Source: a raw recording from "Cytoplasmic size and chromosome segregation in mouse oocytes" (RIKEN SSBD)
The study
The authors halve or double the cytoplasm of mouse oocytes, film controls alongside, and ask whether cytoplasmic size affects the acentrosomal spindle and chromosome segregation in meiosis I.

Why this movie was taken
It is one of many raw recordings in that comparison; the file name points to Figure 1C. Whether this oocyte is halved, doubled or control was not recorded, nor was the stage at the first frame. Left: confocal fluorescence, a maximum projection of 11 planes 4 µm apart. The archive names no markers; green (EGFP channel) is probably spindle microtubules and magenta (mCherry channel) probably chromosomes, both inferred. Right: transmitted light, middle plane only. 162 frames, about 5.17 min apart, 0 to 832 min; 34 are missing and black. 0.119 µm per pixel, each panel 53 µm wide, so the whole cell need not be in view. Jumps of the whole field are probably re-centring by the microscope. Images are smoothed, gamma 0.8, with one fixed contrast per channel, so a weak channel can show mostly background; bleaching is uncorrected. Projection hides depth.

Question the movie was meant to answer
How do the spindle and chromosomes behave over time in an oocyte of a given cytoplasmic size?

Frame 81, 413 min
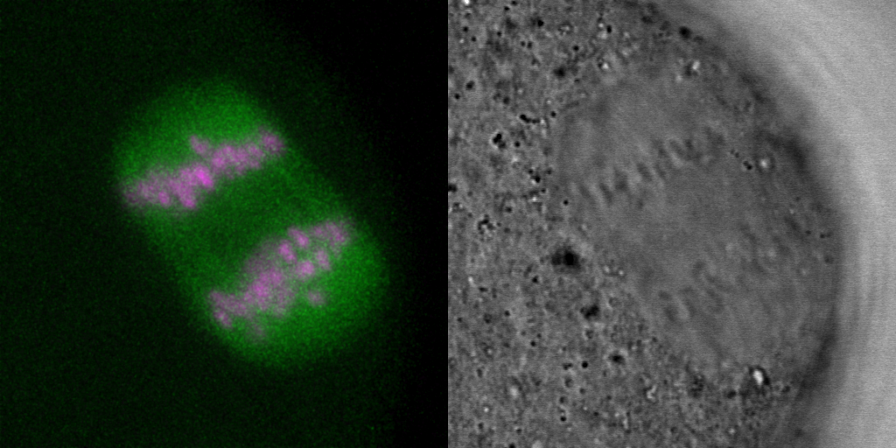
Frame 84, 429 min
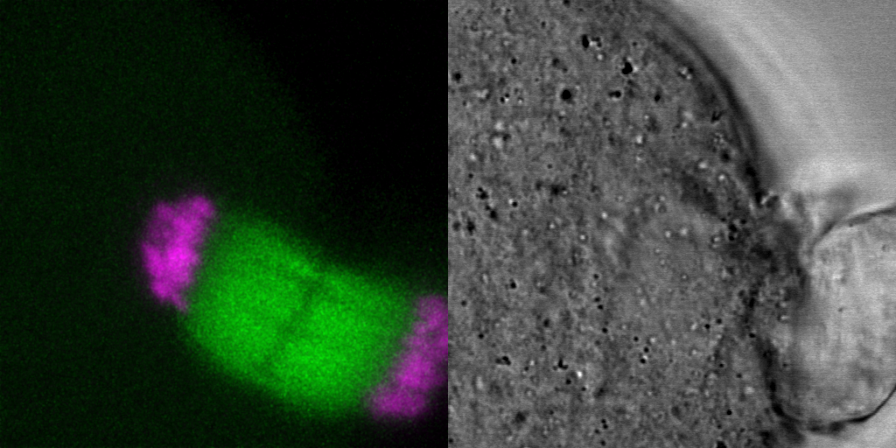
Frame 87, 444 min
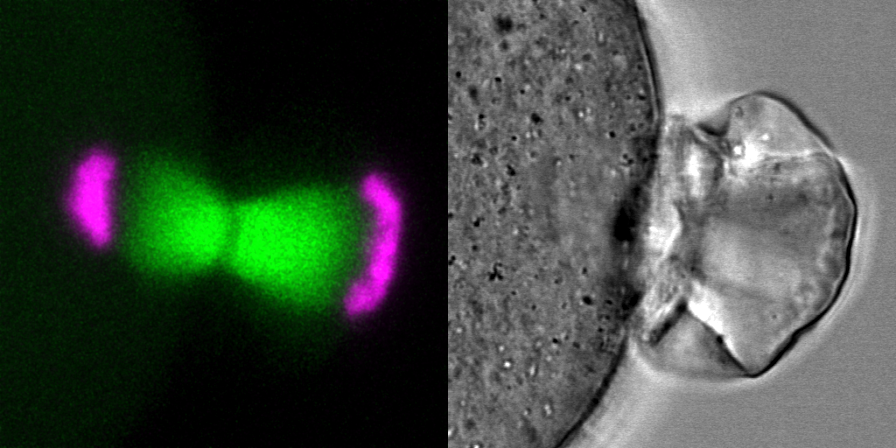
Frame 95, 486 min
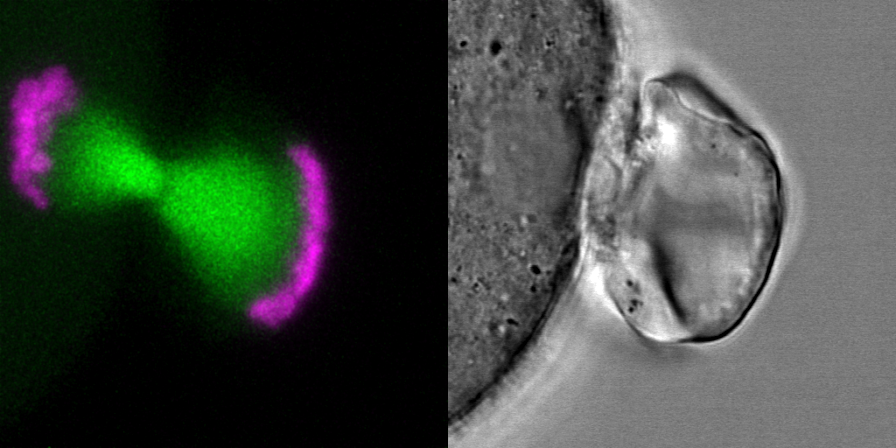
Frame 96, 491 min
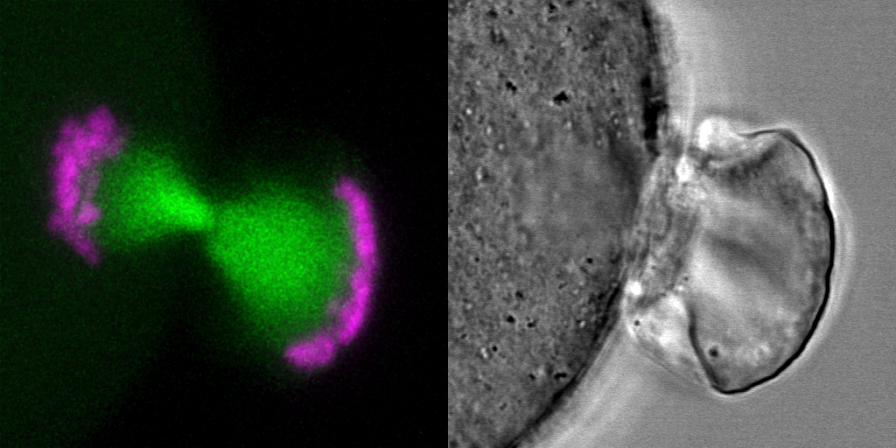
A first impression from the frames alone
Anaphase begins side-on, two cortical bulges form and one wins. Seen: at 413 min the spindle lies oblique, nearly side-on. At 419 min the cortex bulges on both sides of a cleft near midspindle, then the inner bulge subsides and the outer one becomes the polar body. Established: meiosis I spindles usually reach the cortex pole-first, while side-lying meiosis II spindles can make paired bulges. Inference: competition between chromatin-induced caps could rescue asymmetric division late. Another oocyte in this dataset shows the same paired bulges, so it is not specific to fusion.

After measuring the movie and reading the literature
Slanted egg spindle raises two bulges, keeps one
In one of four filmed mouse eggs, and less certainly in a second, the first-division spindle began splitting its chromosomes while not standing upright at the cell surface, the surface bulged on both sides of a cleft, and one bulge sank while the other became the polar body, much as is already described for the second division.

What could not be tested comes first. No actin, myosin or GTPase was imaged, so competition between chromatin-induced caps cannot be examined. My texture test of the main movie's inner bulge failed its control: the region was already smooth before anaphase. The inner bulge also barely exceeds the projected outline and is cut by the field edge. In the main movie it therefore rests on the transmitted-light image alone.

Mouse oocytes normally send the meiosis I spindle to the cortex pole-first. In meiosis II the spindle lies parallel to the surface, raises two protrusions and rotates.

The main spindle is oblique, not nearly side-on: 41-44 degrees from the cortex normal, poles about 10.6 and 19.1 um from the cortex. Frames 79-80 are missing. At frame 82 a cleft faces midspindle with a lobe on each side; at 83 a clear slab lies on the inner side; at 84 that side is smooth. The chromosome axis turns 42 degrees in about 31 minutes.

Of four oocytes, one shows paired bulges clearly: L21. Its poles are 6.9 and 6.4 um from the cortex. Two outline peaks with a notch appear at frames 109-110 and not at 106-107. The spindle bends into a U and turns about 90 degrees in 55 minutes, leaving one polar body. Main is probable, L26 (pole-first) shows one protrusion, and L16 cannot be graded.

The set nearer the cortex at the first anaphase frame won in main (15.5 against 19.0 um), but in L21 the two were level (11.6 and 11.5 um), so no rule follows.

Could the projection or sampling have produced it? The fluorescence outline is a maximum projection and transmitted light is one plane, so an out-of-focus fold could mimic the main inner lobe (about 25%). Projection tends to fill notches rather than make them, so L21's twin peaks are hard to produce that way. Five-minute frames and re-centring prevent a height-time curve for the main lobe.

The nearest account is PMC8448345, which shows this sequence in meiosis II. In meiosis I, PMC6168559 reports one-sided furrowing with non-perpendicular spindles and rescue by later protrusion; its Movie 33, not viewed, might already show paired bulges. The source paper could be read only as an abstract. What remains is a modest new case: one clear oocyte and one probable one. Fusion or enlarged cytoplasm is untested, since treatments were not recorded.

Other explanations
1) In the main movie, one protrusion plus a furrow, the inner lobe being a fold or out-of-focus cortex: about 25%. For: tiny outline residual, field edge, failed texture control. Against: a slab with its own outer membrane at frame 83, gone at 84. Under 3% for L21 (twin outline peaks).
2) Pole-first spindle made to look oblique by projection: about 3%. Projection hides out-of-plane tilt but does not create an in-plane angle of 41 deg with unequal pole distances.
3) Fusion or enlarged cytoplasm as a necessary cause: about 10%, untestable here because treatments are unrecorded. L21 shows the stronger case with fewer spots, but its cytoplasmic size is unknown.
4) Blebbing or photodamage: about 3%; timed to anaphase, flanking the midzone, and both oocytes later form a second spindle in the egg.
5) Field re-centring: rejected as the source of a lobe within one frame, though it prevents registering the lobe between frames.

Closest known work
NEAREST: PMC8448345 (passages read): anaphase II in activated mouse eggs. Two protrusions over the DNA clusters flank a midzone invagination, the spindle rotates, the protrusion over the internalised cluster collapses. Same sequence; differs in being meiosis II.
NEAREST IN MEIOSIS I: PMC6168559 (passages read): untreated oocytes with non-perpendicular cortical spindles (theta >= 10 deg; midzone-cortex 7.1 um, n = 14), one-sided furrowing (n = 11), near-symmetric cleavage or, if migration and protrusion occur (Fig. 8f, Movie 33, caption only, not viewed), extreme asymmetry. Cites Elbaz 2010 (not opened) as suggesting a parallel MI spindle that rotates 90 deg after anaphase. Left as new: the transient paired bulges in MI, not described in the passages read; Movie 33 could show them.
PMC3179692 (passages read): MII cap protrusion plus unilateral furrow and rotation.
PMC3690527 (passages read): Cdc42-GTP and N-WASP in two protrusions in anaphase II, later one; in MI only a cap over the cortical set.
PMC7341875 (passages read): long MI spindles in Nampt-depleted oocytes furrow before protruding; different outcome.
PMC9993042 (passages read): MI actin cap restricted to the proximal pole, MII cap broad; suggests spindle orientation as the reason.

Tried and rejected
Texture of the inner lobe: failed its pre-anaphase control and was withdrawn. Fixed-radius fits at main frame 83: unstable, no height claimed. 'Nearer set wins': 1 of 2, with a tie in L21, dropped as a rule. Leading-pole angle in L21: misleading (45-48 deg, because the cortex curves beside both poles) although pole distances are equal. Spot counts do not give ploidy. L16 angle: foreshortened. Refs 16 and 18 of PMC6168559 not read; a title search did not find the anillin paper.

